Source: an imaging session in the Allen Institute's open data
# A motor cortex neuron starts to burst with surges that were already there

For nearly eight minutes, the one neuron that could bring a thirsty mouse its water did little. The cortex around it was busy. Every two or three seconds while the mouse waited, the local population surged, and about four times in five the neuron failed to join in strongly. Then, around the fifty-first trial, it began to burst with most surges. The surges came no faster than before, but now one was often enough to deliver the water.

Two other things set this session apart. The apparatus usually delivered water even when the neuron was silent, so near-perfect success concealed the change. And a separate group of cells switched on and off for many trials at a time, in a way that could easily be mistaken for learning. All measurements here come from one session in one mouse.

## The circuit and the task

Layer 2/3 of motor cortex is a recurrent network whose cells respond to inputs from sensory cortex and thalamus and excite the deeper cells that command movement. It is normally hard to say which cells are responsible for a success. A brain–computer interface settles that by wiring the outcome to one chosen cell, the conditioned neuron.

In the published version of this task, mice raise that neuron's activity within tens of trials, and most surrounding cells change little. Photostimulation shows accompanying changes in local connections, especially among cells active before the trial starts (Daie and colleagues, 2026, bioRxiv preprint, PMC12991118).

Here, a head-fixed, nine-month-old female mouse was imaged with a two-photon microscope 122 µm deep in primary motor cortex, near the top of layer 2/3, at 58 frames per second. She carried a gene for the calcium indicator XCaMP-G. The records establish neither the labelled cell type nor her amount of previous training. Of 803 candidate cells, 286 gave clear, distinct signals and are described below.

After a 1.7-minute rest recording, she completed 90 trials in 15 minutes and earned 81 rewards. Each trial began with a tone. The conditioned neuron's fluorescence set the speed of a water spout, which had to travel 7 mm within 10 seconds. The gain, meaning spout speed per unit of fluorescence, was cut twice late in the session. Licks registered only when the tongue could touch the spout, over roughly its last 3 mm. No measure of limb movement, posture or pupil size was available.

Activity is given as ΔF/F, the rise in fluorescence relative to baseline. A burst means a peak above 1, and a large burst a peak above 2.

## A subdued neuron still earned water

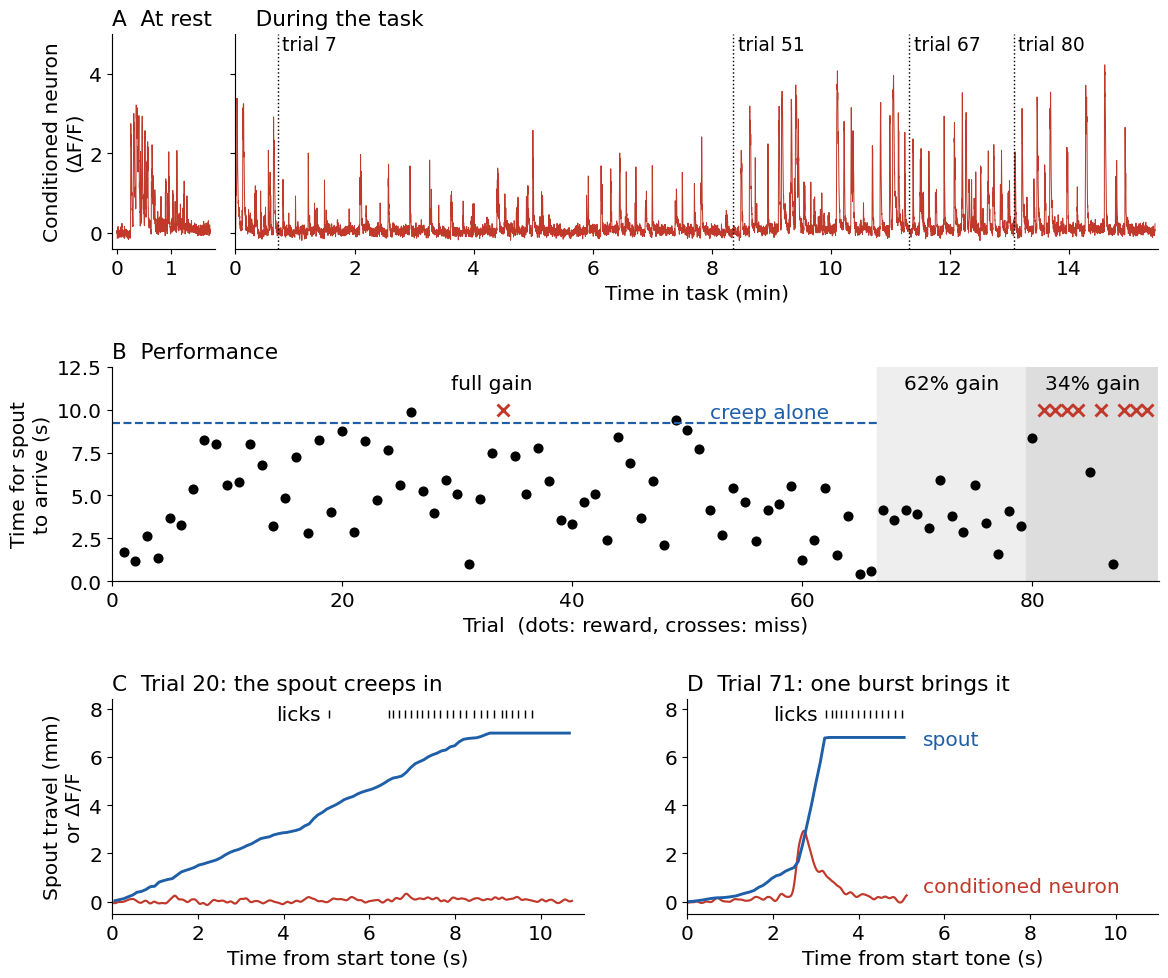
The conditioned neuron opened with two large bursts, which brought the spout in 1.7 and 1.2 seconds. It then subsided. In trials 7–50 it burst on about half the trials and produced only four large bursts, yet 43 of those 44 trials were rewarded.

The explanation lies in the apparatus. The threshold for moving the spout sat slightly below the neuron's resting brightness, so baseline light and measurement noise pushed the spout forward at 0.76 mm per second. That creep covers the distance in 9.2 seconds, just inside the deadline (panels B and C). It accounted for about 64% of all travel in these trials. Eight rewards arrived without any detectable calcium transient, and silent stretches joined end to end would have succeeded about 70% of the time.

The neuron's firing therefore mostly decided how soon water came. A weak incentive may be why it stayed subdued for so long, although one session cannot test that.

## The neuron returned to bursts it could already make

Around trial 51, a little over eight minutes in, the neuron changed. Bursts rose from about 3 per minute in trials 7–50 to 8 in trials 51–79, and large bursts from 0.5 to 5.3. The median peak per trial rose from 1.0 to 2.2, and the typical transient lasted about twice as long. The spout's median journey shortened from 5.7 to 3.8 seconds.

A step described the change somewhat better than a steady climb, explaining 36% against 27% of the variation in peak size. It came 16 trials before the first cut in gain, so a harder task did not provoke it. Nor did the cell simply become easier to see: its baseline brightness changed by only 4%.

The new level was no higher than the neuron had shown without any task. Its mean ΔF/F was 0.45 at rest, 0.12 in trials 7–50 and 0.44 in trials 51–79. The rest recording was short and dominated by one run of bursts, but those reached 3.2, as large as many later ones.

The neuron therefore needed no new capacity to fire. Monkeys learning an interface also reuse existing activity, although that was shown for whole population patterns (Golub and colleagues, 2018, Nature Neuroscience). Given the two fast opening trials, the change could also be a return to something learned earlier, or a shift in the mouse's state.

## The bursts met one increase in difficulty but not the second

The renewed bursting did not pay at first. Six large bursts fell between trials during trials 51–66. In the published protocol, the next trial waits for the neuron to fall quiet, and here one such pause lasted 24 seconds instead of the usual four. Rewards came at 5.4 per minute, against 5.6 before the change.

At trial 67 the gain dropped to 62%, and creep alone could no longer meet the deadline. The neuron delivered all 13 of the next rewards (panel D shows one). Only one large burst fell between trials, and the reward rate rose to 7.4 per minute. Its activity from trials 7–50, replayed at this gain, would have succeeded only half the time. This block is the best evidence that the stronger bursts mattered.

At trial 80 the gain dropped to 34%, and only 3 of the last 11 trials succeeded. Even the activity of trials 51–79 would have failed about a third of the time at this gain. The neuron could still fire hard, and its biggest burst of the session, 4.2, came in this block. But large bursts fell from about 11 to 3 per minute of waiting time, and three more came after the deadline. Weaker feedback from the slower spout, discouragement and satiety could each explain that.

## Most bursts ride on a surge of the whole population

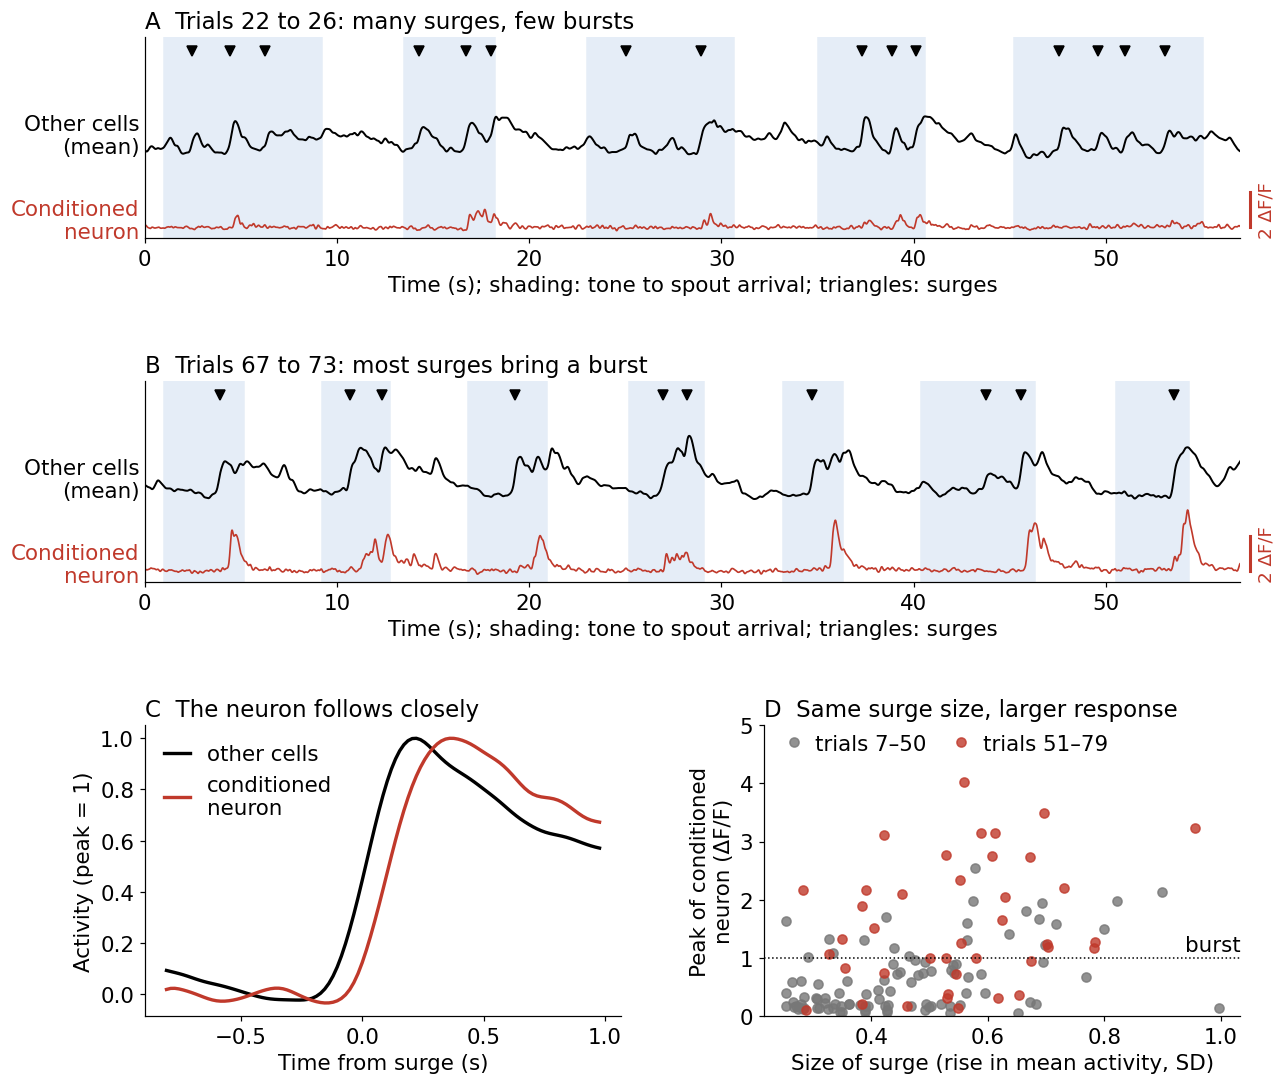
The conditioned neuron rarely acted alone. Of 279 cells lying outside its immediate surroundings, 189 (68%) increased their activity with its bursts and 10 decreased. Chance would give one or two of each.

Surges, meaning sharp rises in the population's mean activity, belonged mainly to the waiting period. In trials 7–79 they occurred 21 to 23 times per minute between tone and spout arrival, against about 5 per minute after a reward and 7 at rest. Of 58 bursts during trials, 49 began within about half a second of a surge, where chance would give a third.

The population rose about 0.1 seconds ahead of the neuron (panel C), and several dozen cells were already rising before a burst began. The tongue first touched the spout a median of 0.76 seconds after burst onset. The start of the surge therefore cannot be a response to the spout's rush forward, or to water. The neuron's place in the surge was ordinary, however: about six in ten responsive cells rose before it.

Stray light from the surrounding mesh of axons and dendrites does not explain the shared activity, since 166 cells still took part when that background was subtracted in full. Dim, nearly inactive spots in the image changed at most one eighth as much as the active cells, which argues against an artefact of brain motion.

The conditioned neuron probably shares an excitatory drive with the other cells and bursts only when that drive is strong enough or of the right kind. My guess is that each surge accompanies an attempted movement, such as a push of the paws or a reach of the tongue that falls short of the spout. Movement-related activity is widespread in the mouse brain and particularly strong in motor areas (Wang and colleagues, 2025, Nature Neuroscience, PMC12779545).

The neuron was not tied to a single pattern. Seven bursts between trials came with population patterns only weakly like those within trials (correlation 0.21).

## Surges became more effective without becoming more frequent

The population surged 23 times per minute of waiting in trials 7–50 and 21 times per minute in trials 51–79. What changed was the neuron's response (panels A and B). It burst with 22 of 104 early surges (21%) and 26 of 40 later ones (65%). An average trial took 1.4 surges instead of 2.4. There was a hint of improvement before the step, from 16% to 26% across the two halves of the early period. After the second cut in gain, about half of surges still brought a burst, but surges fell to 13 per minute.

Surges in trials 51–79 were about 28% larger than early ones, but size is only part of the explanation. For a surge of the same size, the neuron's peak was about twice as high (panel D). Nor was the early figure merely diluted by surges tied to licking the spout. With the spout still out of reach, recruitment rose from 19% to 67%.

The neuron kept its partners while outgrowing them. Its relationship to the other cells in trials 7–50 predicted its later moment-to-moment activity with a correlation of 0.81. Much of that reflects the shared surge, since the population's mean or the background glow alone gave about 0.67. Yet the relationship predicted only about a sixth of the neuron's increase.

The change favoured the conditioned neuron without being confined to it. Its mean response to a surge tripled, while that of the other cells grew by about half. In all, 66 of the 286 cells responded significantly more and 10 less. The conditioned neuron's increase ranked fourth in ΔF/F, and twelfth relative to each cell's own variability. It was near the top, as in the published work, but nearly a quarter of the population rose with it.

Stronger synapses from early-rising cells onto the conditioned neuron would produce this result, and would fit the published connectivity changes. So would less inhibition, or a slightly different movement that suits this cell better. Because both spiking and the indicator are nonlinear, a modest increase in input could look like a large increase in response. The recording cannot choose among these mechanisms.

## Another group of cells switched on and off in blocks

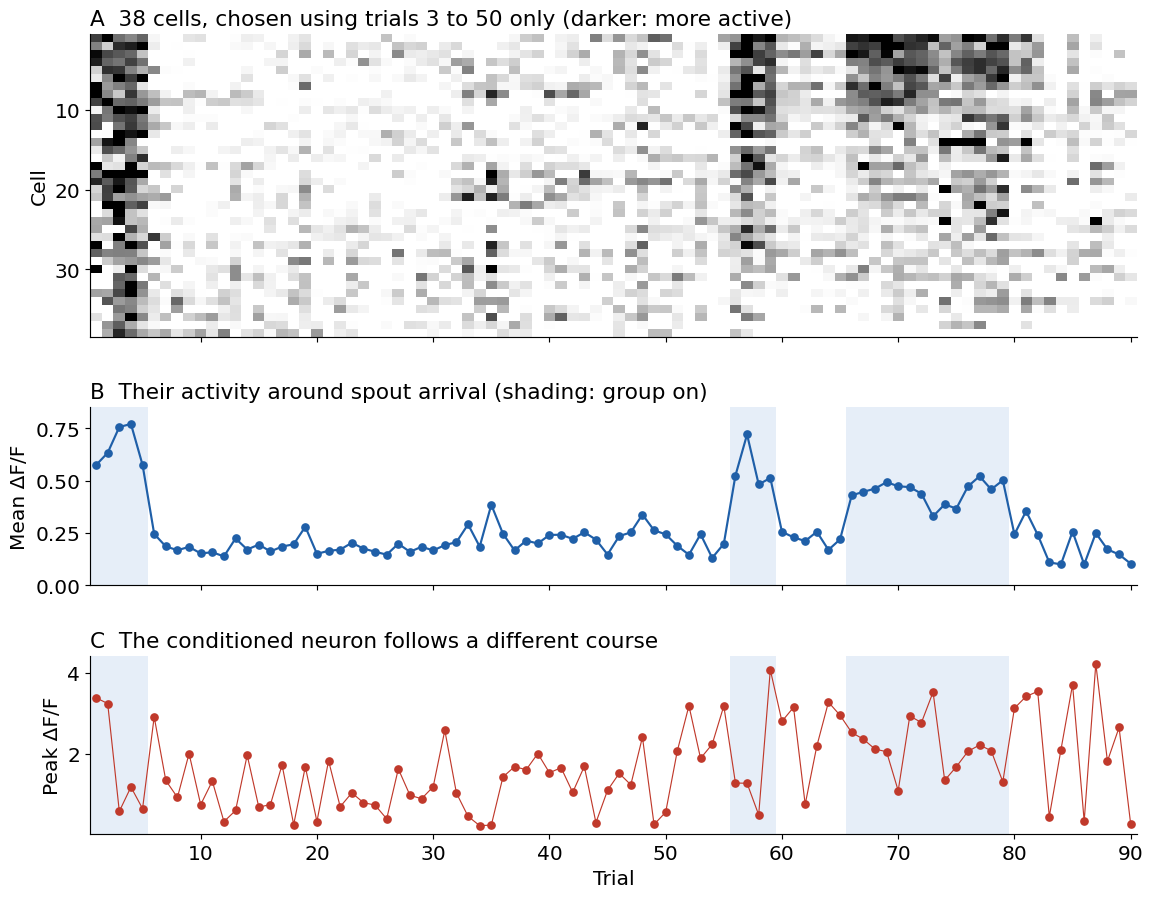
Thirty-eight cells, 13% of the population, were strongly active around spout arrival in the first five trials and then dropped to about a third of that level. They stayed low for 50 trials. They came back in trials 56–59, dropped out in trials 60–65, and returned for trials 66–79. Each transition was largely complete from one trial to the next.

The return was not built into their selection, which used only the first 50 trials. In the later on-blocks their mean ΔF/F was 0.47, against 0.20 in the neighbouring off-blocks. Thirty-seven of the 38 moved in the same direction, although a core of about ten carried much of the last episode. The rest of the population changed far less, from 0.25 to 0.29, and about 20 cells were significantly less active when the group was on.

The group's link to performance is unclear. In trials 51–79 the spout's journey took about 3.8 seconds in either state, and the mouse made 16 licks per trial with the group on and 18 with it off. But most on-trials had the lower gain, and the group faded just as success collapsed. The conditioned neuron changed five trials before the group returned, and its peaks were, if anything, smaller with the group on (2.1 against 2.8, not a significant difference).

A shift in focus is unlikely. These cells' resting brightness differed by only 4% between states, and their signal rose ten times more than the background around them. Few of them appeared to be immediate neighbours.

Both returns followed long bursts of the conditioned neuron between trials. My guess is that the mouse shifted her body at those moments and then held a new posture, so that the same effort engaged different cells. Motor cortex in freely moving rats does encode posture (Mimica and colleagues, 2023, Nature Communications, PMC10319800). A sustained change in arousal is the other main candidate.

Either way, a comparison of early with late trials would have counted these cells as learners. Two of the three cells whose surge responses grew more than the conditioned neuron's belong to this group. Their activity had already been high in the first minute, and it could vanish again within a trial.

## Cells rose with the first lick, and with the spout's withdrawal

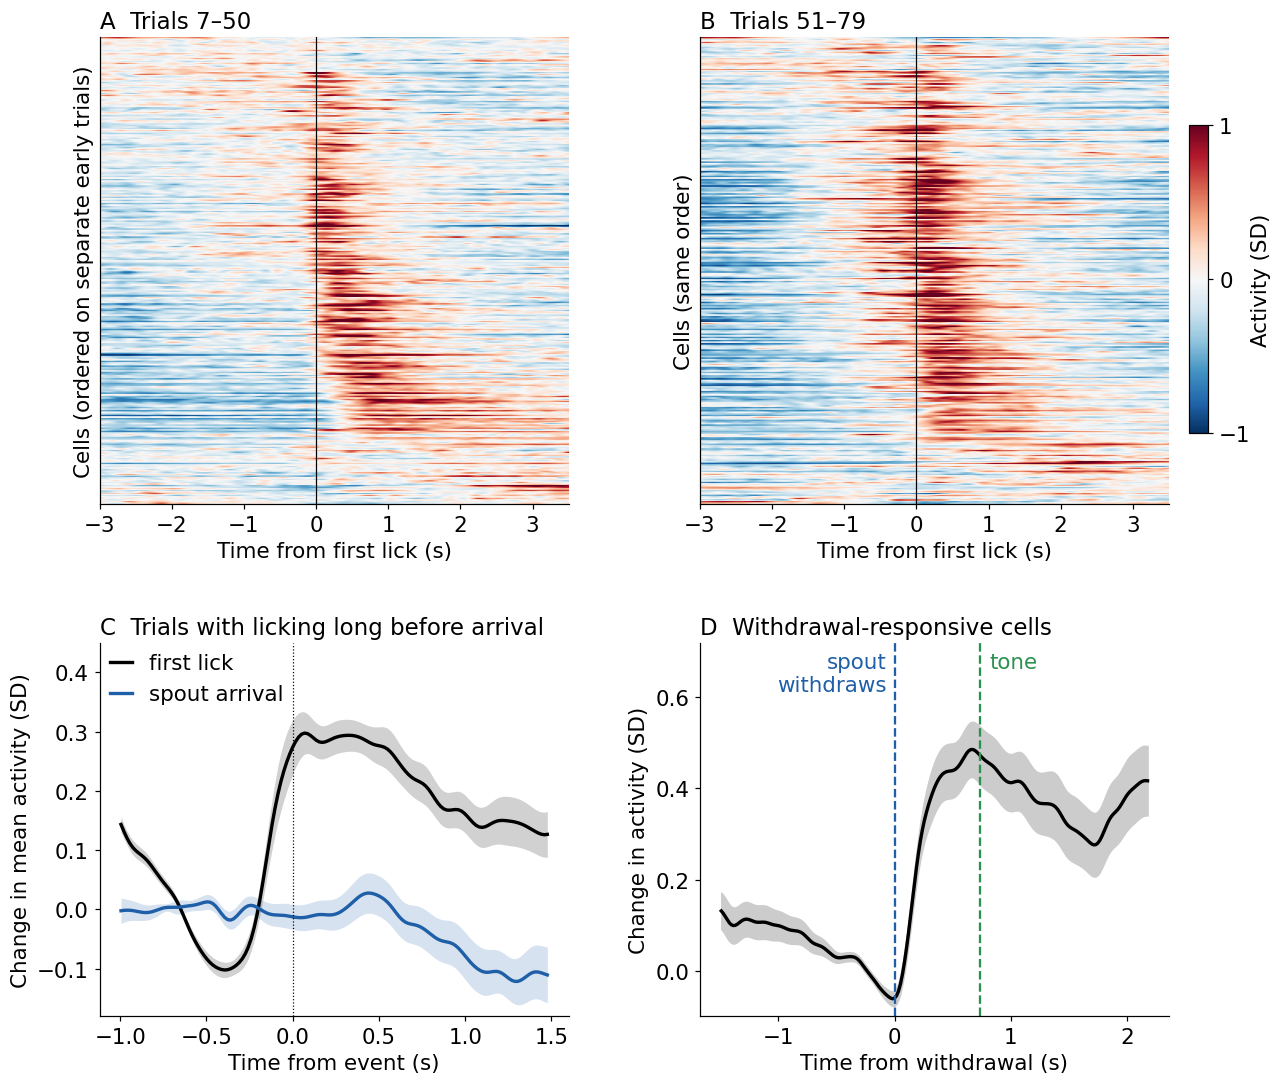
At any instant the population was sparsely active. The median cell produced 4.6 clear transients per minute, with the middle 80% of cells between 1.7 and 11.5. Typically 9% of cells were clearly active at once, and the most active tenth supplied 41% of the transient signal. These figures leave out the many faint or silent cells.

In the last second of the spout's approach, 169 cells were elevated and 13 suppressed. Activity peaked about 0.3 seconds after arrival, and then 117 cells declined while only 31 climbed further. The rise was tied more closely to the start of licking than to arrival. In 15 early trials the mouse began licking the creeping spout more than 1.5 seconds before it arrived. There, 62 cells rose at the first lick and only 14 at arrival, and the population's mean barely registered the water (panel C). Its rise began just before contact, so it probably reflects the reach of the tongue or movements that accompany it.

Cells largely kept their timing around the first lick (panels A and B). Among 180 cells with repeatable early timing, response profiles correlated at 0.69 between early and late trials, compared with 0.73 between separate sets of late trials and 0.45 between different cells. In later trials activity also built up before the lick, as expected when a surge itself brings the spout within reach.

The clearest event at the start of a trial came before the tone. Withdrawal of the spout, about 0.74 seconds earlier, excited 55 cells and suppressed about 20, beginning within about 0.2 seconds (panel D). The tone was followed by a rise in only 10 to 20 cells and a fall in about 15, and the nearly fixed interval makes even those hard to attribute to sound. The withdrawal response persisted when no licks were registered. It probably reflects whisker contact, motor noise or the mouse's reaction to them.

The conditioned neuron had no reliable response to withdrawal or tone. Even in trials 51–79 its bursts began at widely scattered times, with a median of 2.4 seconds after the tone, which suggests that they were self-initiated.

## One trial left little trace on the next

Once slow changes were set aside, the size of the conditioned neuron's peak did not predict its next peak (correlation −0.04). Nor did one trial's duration predict the next (−0.12). Population activity just before the tone did not forecast how quickly water would come. Strong and weak trials did alternate during trials 7–28 (−0.56), but the pattern disappeared afterwards and may be chance. Misses were too few, and too concentrated at the end, to show how failure affects the next attempt.

The switching group's activity did carry over between trials (0.67 across trials 51–79), but mostly because its states lasted so long. Within a state the correlation was about 0.3.

The circuit thus seems to work on two timescales. Brief surges recur every few seconds, each a fresh chance to recruit the conditioned neuron. Slower conditions, lasting from under a minute to many minutes, appear to determine which cells those surges reach. In this session, the faster trials came with a change in those slower conditions. Whether that change lay in the synapses or in what the mouse did with her body remains open.

